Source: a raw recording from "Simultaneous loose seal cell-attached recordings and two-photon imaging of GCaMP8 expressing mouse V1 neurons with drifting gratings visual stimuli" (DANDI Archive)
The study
The authors express one of several green calcium sensors (jGCaMP8s, 8m or 8f, jGCaMP7f, XCaMP-Gf) in visual cortex neurons by AAV and ask how quickly and sensitively each sensor's fluorescence reports action potentials.

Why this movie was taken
It is one recording of many, not chosen for what it shows, and may be uneventful. Lightly anaesthetised male mouse 479572, layer 2/3, logged depth 71 µm, sensor jGCaMP8s (brighter when calcium rises, in cell bodies and neuropil). A loose-seal pipette records one fast-spiking interneuron, about 18% from the left and 83% from the top of each panel. Top panel: fluorescence, fixed contrast. Bottom panel: dF/F against each pixel's 25th percentile in this clip, black -16.2%, white +141.5%, extra smoothing, dim pixels damped. Imaged at 122 Hz, 30 raw frames averaged per frame (about 0.25 s), so single spikes and fast kinetics are blurred. 243 frames, 0 to 59.52 s; 0.39 µm per pixel. Motion-corrected by the authors; bleaching not corrected. Full-field gratings (1 Hz) last 2 s, starting every 4 s from 1.7 s; directions in order: 135, 135, 315, 0, 225, 180, 0, 45, 225, 90, 135, 180, 45, 315, 45° (last cut by clip end).

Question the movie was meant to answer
Does fluorescence in the recorded neuron, other cells or neuropil change over time, and does any change relate to the gratings or to the recorded neuron's spikes?

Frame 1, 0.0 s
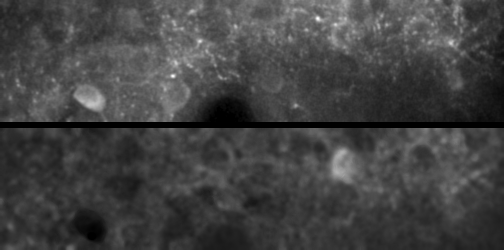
This is superficial layer 2/3 of mouse visual cortex, where neuron cell bodies sit in neuropil, a mesh of axons, dendrites and synapses. When a neuron spikes, voltage-gated channels let calcium in; jGCaMP8s binds it and brightens, then dims as pumps and buffers clear the calcium. In other work, mouse V1 pyramidal cells are often tuned to grating direction, whereas parvalbumin cells, the main fast-spiking class, pool input from many neighbours and are broadly tuned (PMC4460767). The gratings will test whether the recorded interneuron, its neighbours and the neuropil follow the stimulus.

No grating has appeared yet, so this frame samples ongoing activity. The recorded interneuron is the bright oval soma at lower left, yet its dF/F is the darkest in the field, below its own 25th percentile. It therefore holds plenty of sensor but is in a low-calcium phase, and the pipette agrees: no spikes are counted in this first second. One dim soma right of centre is clearly elevated, with a crescent of high dF/F consistent with cytoplasm around a nucleus that largely lacks sensor, so it was probably spiking spontaneously. The neuropil is about 20% above baseline, probably from spontaneous input. The dark round gap at the lower edge is probably a vessel.

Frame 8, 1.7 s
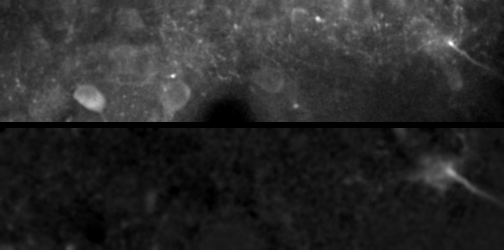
The cortex is still in ongoing activity: everything here starts before the first grating, whose onset only coincides with this frame. The elevated cell right of centre loses its calcium signal within about a second, after brief elevation along oblique processes on either side of it, which are probably its dendrites.

A branched process near the right edge is already raised at 0.2 s and brightens abruptly at 1.2 s, including its bright node, the straight branch running outward and a thinner branch toward the midline. The thin branch then fades first, while the node, straight branch and surrounding haze remain elevated but dimmer at 1.7 s. This suggests dendritic calcium entry from a spike burst or local dendritic spike in a neuron whose soma is probably outside the plane.

Neuropil calcium falls from about 20% above baseline to near baseline by 0.7 s, far too quickly for bleaching, and jumps briefly again with the dendritic event. Several somata then look clearer mainly because the mesh around them has dimmed. The recorded interneuron stays low with no transient, and the pipette counts no spikes in these two seconds.

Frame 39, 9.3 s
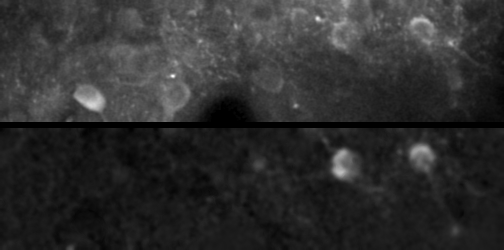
The first two gratings, both at 135°, drive the neuropil. It brightens across the field during each, with axon- and dendrite-like puncta sharpening, falls soon after the first ends, and sinks below its pre-grating level by 5.4 s before rising again at 6.4 to 6.9 s. This repeated rise and fall fits visually evoked calcium in many axons and dendrites better than bleaching or slow drift. The second response peaks lower, but it starts from a deeper trough and climbs about as far, roughly 25% of baseline, so there is no clear adaptation.

At 9.1 to 9.3 s, about 1.5 s after the second grating and before the third, two ring-shaped somata at upper right light up, the left one first, along with faint attached processes, while the neuropil stays low. They were not distinctly elevated during either grating, so this is probably spontaneous spiking, with calcium also entering their dendrites.

The recorded interneuron fires four spikes in the third second and three in the seventh, both within gratings, and none in the other seconds before 9 s. Its dF/F rises only about 7 to 8% each time, little different from the surrounding mesh, so a weak visual response is possible but its calcium barely shows it.

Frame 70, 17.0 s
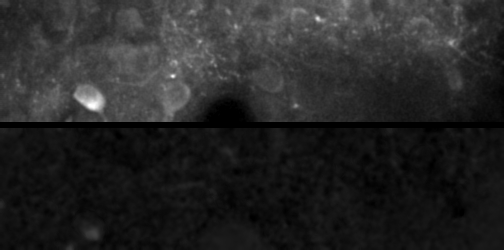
The fourth grating (0°) recruits individual neurons more strongly than any grating so far, although the neuropil rises no higher than before. At 14.0 to 14.5 s the left upper-edge soma and then the left ring cell of the earlier pair become intense, probably from spike bursts. The ring cell has largely faded by 15.7 s, around grating offset, while the upper-edge soma peaks again near 15.4 s before falling. Direction tuning is possible, but the ring cell also fired before the third grating, and one trial cannot settle it.

The third grating (315°) evokes a neuropil rise that is as high at onset but gone within about a second. At its onset the right ring cell and the branched right-hand dendrite brighten, and at 10.3 s a small soma near the upper edge lights up with its forked dendrite, consistent with spikes spreading into the tree.

The recorded interneuron shows its first distinct calcium rise at 13.0 to 13.3 s, just before the 0° grating, in the second when the pipette counts five spikes. It decays over the next two to three seconds and begins to rise again from 16.5 s while the neuropil falls quiet. Both rises are strongest on one side of the soma and probably reflect spontaneous firing.

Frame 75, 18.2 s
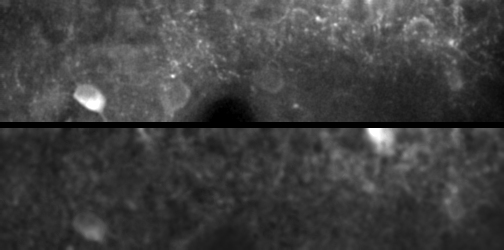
The fifth grating (225°, onset 17.7 s) recruits the local network within about 0.3 s. Neuropil calcium, at its lowest just before onset, is up across the field by 18.0 s and higher by 18.2 s, most strongly toward the upper right, as expected when visual input activates many axons and dendrites together. A soma at the upper edge, to the right of the one that led during 0°, rises fastest and is near the top of the dF/F scale by 18.2 s, probably from a spike burst. A dim soma near the right edge and faint processes join more weakly.

The recorded interneuron behaves differently: its calcium starts rising about a second before the grating, while the neuropil is still falling, then steepens after onset, spreading from one side to most of the soma and reaching about 40% above baseline by 18.2 s without levelling off. The pipette counts nine spikes between 17 and 18 s, against at most five in any earlier second, so this is a real increase in firing. It began spontaneously and was probably boosted by the stimulus. A neighbouring soma only seems to fade, because the mesh around it brightens.

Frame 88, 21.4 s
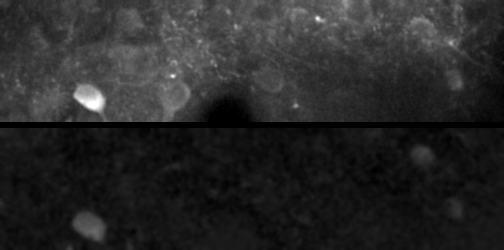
The grating response is ending and the local network is falling quiet, while the recorded interneuron comes down slowly from its strongest firing so far. Neuropil calcium holds a plateau for most of the 225° grating, is falling by its end at 19.7 s, and is very low by 21.4 s, just before the next stimulus.

Individual cells follow different timings. The right upper-edge soma is high at 18.2 s, dips, and is high again at 19.2 s. That one-second spacing could reflect firing locked to the 1 Hz grating cycle, as in simple cells, but two peaks are weak evidence. The soma near the right edge stays elevated from 18.7 to 19.7 s, then decays. Both ring cells flare near grating offset; for the left one this weakens the case for exclusive 0° tuning. The branched right-hand dendrite brightens after offset, again not stimulus-locked.

The interneuron's calcium climbs to about 60% above baseline at 19 s and then falls to about 34% by 21.4 s. The pipette counts 15, 6, 4 and 0 spikes in the successive seconds from 18 s, so calcium outlasts the burst. It decays much more slowly than in the neuropil, probably because clearance from this large, heavily buffered soma is slow.

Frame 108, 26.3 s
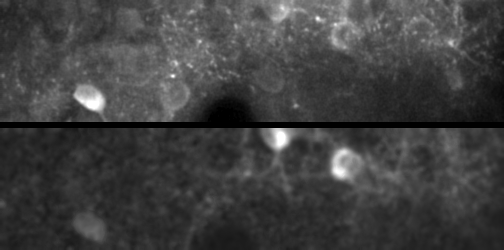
The network responds to two gratings of the same orientation but opposite direction, 180° and then 0°, with near silence between. Within 0.4 s of 180° onset, the left upper-edge soma and its branching proximal dendrites fill with calcium, probably from a spike burst propagating back into them. By 23.1 s it has largely faded, while the left ring cell is moderately elevated; by 25.6 s neuropil and both cells are low.

At 26.3 s, 0.6 s into the second 0° grating, both somata are intense and the same dendrites reappear, as in the first 0° trial. The left upper-edge soma has now led during 0°, 180° and 0°, but barely exceeded its surroundings during 225°. The right upper-edge soma, which led during 225°, stays near neuropil level here. These two neighbours therefore look tuned to different orientations, rather than broadly tuned. The ring cell repeats its strong 0° response, with a weaker, later one to 180°.

The recorded interneuron's calcium falls during 180°, when no spikes are counted from 21 to 23 s, and recovers after that grating ends. It rises again by about 10% of baseline around the second 0° onset, with four and five spikes in successive seconds, so it is modestly active rather than unresponsive.

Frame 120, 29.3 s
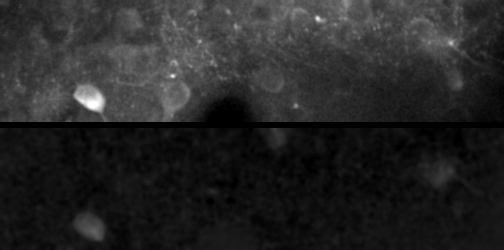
The second 0° grating (25.7 to 27.7 s) recruits cells in sequence, then the network falls quiet before the next stimulus. The left upper-edge soma's calcium drops within about a second of its 26.3 s peak, with a clear rebound to about two thirds of that peak at 28.5 s, after offset. The left ring cell stays intense through 27.5 s and has largely cleared by 28.3 s, so its firing probably lasted most of the grating, longer than in the first 0° trial.

The branched right-hand dendrite rises by 26.6 s and peaks near offset at 27.5 to 27.8 s. Its straight branch then fades, leaving a diffuse glow around the node. Thin processes can clear calcium quickly because of their high surface-to-volume ratio; the lingering glow may be an out-of-focus soma or thicker dendrites.

The recorded interneuron's calcium slips from about 42% to 27% above baseline as the neuropil falls to its floor, yet stays far above where it began the recording. The pipette counts two to five spikes each second, so continued low-rate firing and slow calcium clearance can account for this raised level.

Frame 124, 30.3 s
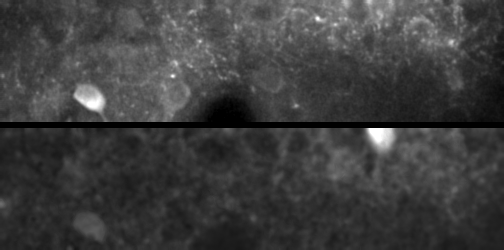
The eighth grating (45°, onset 29.7 s) wakes the quiet network, with one soma leading. Just before onset, at 29.5 s, thin oblique processes brighten briefly in several places and have largely faded by 29.8 s, probably spontaneous calcium entry in dendrites or axons, though tissue movement could produce similar streaks.

By 30.0 s, 0.3 s into the grating, the right upper-edge soma is intense, and a branching process below it fills too, consistent with spikes propagating back into a proximal dendrite. By 30.3 s the soma is at the top of the dF/F scale while its branches are hard to separate from the rising neuropil. This is the cell that led during 225°, the opposite direction of the same orientation, and it stayed near neuropil level during 0° and 180°, which points to orientation tuning. The left upper-edge soma, active during 0° and 180°, does not respond here. The left ring cell rises only modestly so far, weaker than during 0°.

The recorded interneuron shows no distinct onset response; its calcium stays nearly level while neuropil calcium climbs around it.

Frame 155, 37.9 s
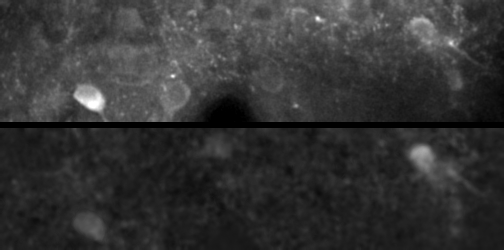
The 45° grating recruits more cells as it continues, and then 225° brings a quick, field-wide response. At 31.0 s, late in 45°, the right upper-edge soma peaks again, and both ring cells and the soma near the right edge join; by 31.5 s the left ring cell is fading while the right one stays intense. The left ring cell therefore also responds to 45°, only later, which weakens a narrow 0° preference.

After near silence at 32.7 s, neuropil calcium begins to rise at about 33.4 s and is high by 33.9 s, 0.2 s into 225°. The left upper-edge soma leads this time, although it was weak in the first 225° trial; the right upper-edge soma and right ring cell peak at 34.2 s. By 36.6 s activity has collapsed, apart from a triangular, pyramidal-like soma, probably firing spontaneously.

At 37.1 to 37.4 s, before the 90° grating, the right ring cell and branched dendrite flare together, still visible at 37.9 s. A haze bridges them; they may be one neuron, although the dendrite has brightened separately before.

The recorded interneuron jumps from about 39% to 55% around 225° onset, with 11 spikes between 33 and 34 s. Both 225° gratings so far have coincided with its largest bursts, a possible visual response.

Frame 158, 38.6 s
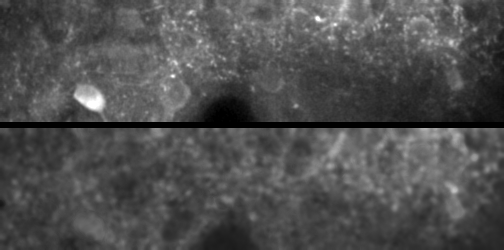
The 90° grating (onset 37.7 s) now drives the local network, while activity that began before it dies away. By 38.1 s, 0.4 s after onset, neuropil calcium is up across the field, and it keeps building through 38.6 s, most strongly at upper right, reaching its highest level so far as visual input activates many axons and dendrites. A further upper-edge soma, between the left ring cell and the right upper-edge soma, brightens by 38.1 s and then sinks into the surrounding neuropil by 38.4 s, consistent with a short onset burst.

The right ring cell loses most of its signal by 38.1 s and shows no renewed rise, so its firing was probably spontaneous and 90° has not driven it so far. By 38.6 s an oblique process beside the right upper-edge soma stands out, probably a dendrite, and the dim soma near the right edge is rising.

The recorded interneuron's dF/F rises from about 33% to 44% as the neuropil rises, though it stands out less because the mesh around it brightens more. Seven spikes are counted from 37 to 38 s and five in the next second, so it is firing; scattered neuropil light may add to the rise.

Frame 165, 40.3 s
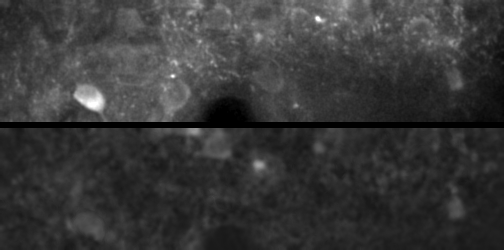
The 90° grating holds the neuropil's calcium up until it ends at 39.7 s, then the network falls quiet. The neuropil stays high through 39.4 s, is fading by 39.8 s and drops steeply by 40.1 s, so visually driven input to these axons and dendrites has probably largely stopped and calcium is being cleared.

Cells differ in timing. The right ring cell flares at 38.9 s, about 1.2 s into the grating, and mostly fades into the neuropil by 39.1 s, consistent with a brief burst. The soma near the right edge and the process above it build up through the grating, outlast the neuropil, and are dimming by 40.3 s, which suggests longer firing.

At 40.3 s a soma left of centre and a small spot beside it brighten. The spot climbs while the neuropil is still falling, so this is probably spontaneous activity in a neuron and a nearby process.

The recorded interneuron's calcium falls from about 44% to 29% above baseline as the neuropil collapses, part of which may be loss of neuropil light around it. It still fires about four spikes per second, with no distinct offset response.

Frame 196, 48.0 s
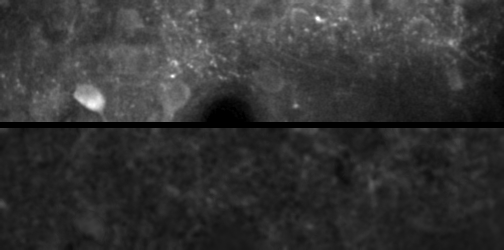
Between gratings the network produces its most striking activity of this stretch, while the next two gratings themselves evoke little. At 40.6 to 40.8 s, a second after 90° ended, the soma left of centre and its neighbouring spot peak, the left upper-edge soma flares strongly, and the right ring cell joins as neuropil calcium rises across the field. This looks like a spontaneous network event.

Neuropil calcium is near its floor at 41.6 s, then rises moderately with 135°. At 42.1 s the small upper-edge soma with a forked dendrite lights up briefly; it was active in the same way during 315°, the opposite direction. At 44.8 s, in the next gap, the right ring cell becomes intense with another field-wide neuropil rise. The 180° grating at 45.7 s then brings no increase above the raised level before it, and the left upper-edge soma, so active in the first 180° trial, stays quiet. Adaptation or a shift in brain state could explain this.

The recorded interneuron's calcium dips to 25% above baseline at 41.6 s, rises to 38% in the 44.8 s event, when six spikes are counted, and declines to about 15% by 48.0 s as its firing drops to two spikes per second or fewer.

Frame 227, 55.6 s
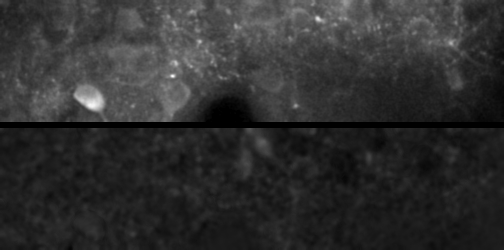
The local network repeats earlier patterns. From 48.5 s the left ring cell fills with calcium, and at 49.2 s, 1.5 s after the 180° grating ended, the right ring cell joins it with a thin process also lit. The pair fired in a similar gap at 9.1 to 9.3 s, also left cell first, which suggests spontaneous co-activation, perhaps through shared input. Both have largely cleared by 50.4 s.

The 45° grating then drives the right upper-edge soma at 0.5 s and again at 1.5 s, one peak per grating cycle, much as in its earlier 225° and 45° responses. Such locking is typical of simple cells. The left ring cell rises only late, strongest around offset at 51.9 s, with the soma near the right edge, while the right ring cell is not clearly re-driven this time.

At 53.1 s the neuropil is near baseline and oblique processes stand out, from spontaneous activity or tissue shift. The 315° grating evokes only modest neuropil calcium, gone by 55.6 s, when the small upper-edge soma with the forked dendrite is active again, as in the first 315° trial. The recorded interneuron's calcium stays between about 10 and 20% above baseline, with zero to four spikes per second and no clear grating response.

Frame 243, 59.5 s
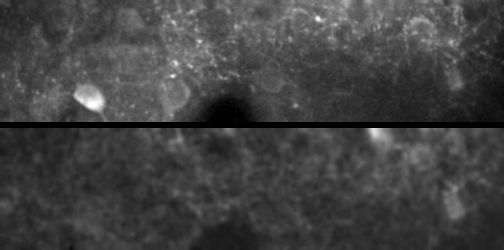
The network falls silent, then answers the last grating, 45°, much as before. After 315° ends at 55.7 s, neuropil calcium sinks to its floor by 56.8 s. At 57.3 s, just before the next onset at 57.7 s, the tapered left upper-edge soma brightens with little neuropil change, probably firing spontaneously; it does not respond to the 45° grating that follows.

By 58.3 s, 0.6 s into 45°, the right upper-edge soma is strongly active, while the neuropil has risen more modestly. The soma dips by 58.8 s and peaks higher at 59.0 s, near the top of the dF/F scale, before declining. It has now given two peaks, about 0.5 and 1.3 to 1.5 s after onset, in all three 45° trials and in the first 225° trial, good evidence that its firing follows the 1 Hz grating cycle. The soma near the right edge builds through the grating, and the right ring cell joins late, more weakly than in the first 45° trial.

The recorded interneuron steps up slightly at 57.3 s, when four spikes are counted in that second, and rises from about 12% to 28% above baseline through the grating, with six spikes in the last second. Some of this rise may be neuropil light, but it is probably firing more.

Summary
In superficial layer 2/3, visual input activates axons, dendrites and some neurons. Spikes and synaptic activity let in calcium, which jGCaMP8s reports, and the signal falls as calcium is cleared. Most gratings raised neuropil calcium within about 0.5 s, on average by 13% of baseline at about 1 s, and it usually fell after offset. The steepest rise came with the first 225° and the highest level with 90°, while 315° faded quickly and the second 180° trial evoked no rise.

Several somata gave much larger transients with different preferences. The right upper-edge cell responded to 225° and 45°; the left one to 0°, the first 180° and the second 225°, with its proximal dendrites filling; a small cell with a forked dendrite to 315° and the later 135°. Other activity fell outside gratings, including the ring-cell pair (9.3 and 49.2 s), the branched right-hand dendrite, and network events at 40.6 and 44.8 s.

The recorded interneuron was low at first, rose briefly at 13.3 s, climbed from about 17 s to a peak of about 60% at 19 s, stayed raised through the 20s and 30s, and declined from about 45 s.

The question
Largely yes. Neuropil and several neighbours clearly change with the gratings: the right upper-edge soma is intense at 18.2 s during 225°, the network is almost silent at 29.3 s between gratings, and that soma and the right-edge soma are active at 59.5 s during 45°.

The recorded interneuron changes with its own spikes. Its calcium steps up at 13.3, 17 to 19, 33.7 and 44.8 s, when the pipette counts 5, 30 (over 17 to 20 s), 11 and 6 spikes. A running sum of its spikes that decays over about 6 s matches its calcium closely (correlation 0.97, against at most 0.68 when the spikes are shifted in time). The link to gratings is weak: it fired about 3.8 spikes per second within gratings and 2.0 between them, not a firm difference over 15 trials. Its two largest bursts accompanied the two 225° gratings, but the first began before onset. The 0.25 s averaging and one-second spike counts hide single-spike responses.

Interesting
1. The interneuron's calcium decays over several seconds, whereas in a pyramidal neuron recorded in the same mouse the best match is about 1.5 to 2 s. Each burst therefore leaves calcium raised long after firing has slowed. Strong buffering, for example by parvalbumin, or a slowly clearing bright soma could explain it. The slow decay is fairly certain; the cause is a guess. Test by imaging single spikes at full frame rate in identified parvalbumin and pyramidal cells, with a calcium-insensitive red marker.

2. Close neighbours prefer different orientations: the right upper-edge cell the 45°/225° axis, the left one mostly 0°/180°, the forked cell 135°/315°. This fits the mixed map of mouse V1. The right upper-edge cell also gave two peaks about one grating cycle apart in all three 45° trials and the first 225° trial, as a simple cell would. Confidence is moderate, with few trials each. Test with many randomised trials and varied starting phase and temporal frequency.

3. The two ring cells lit up together at 9.3 and 49.2 s, each about 1.5 s after a grating and with the left cell first. Shared input or a delayed offset response could explain this; two events make confidence low. Test with long grey-screen recordings, shuffled event times and paired recordings.

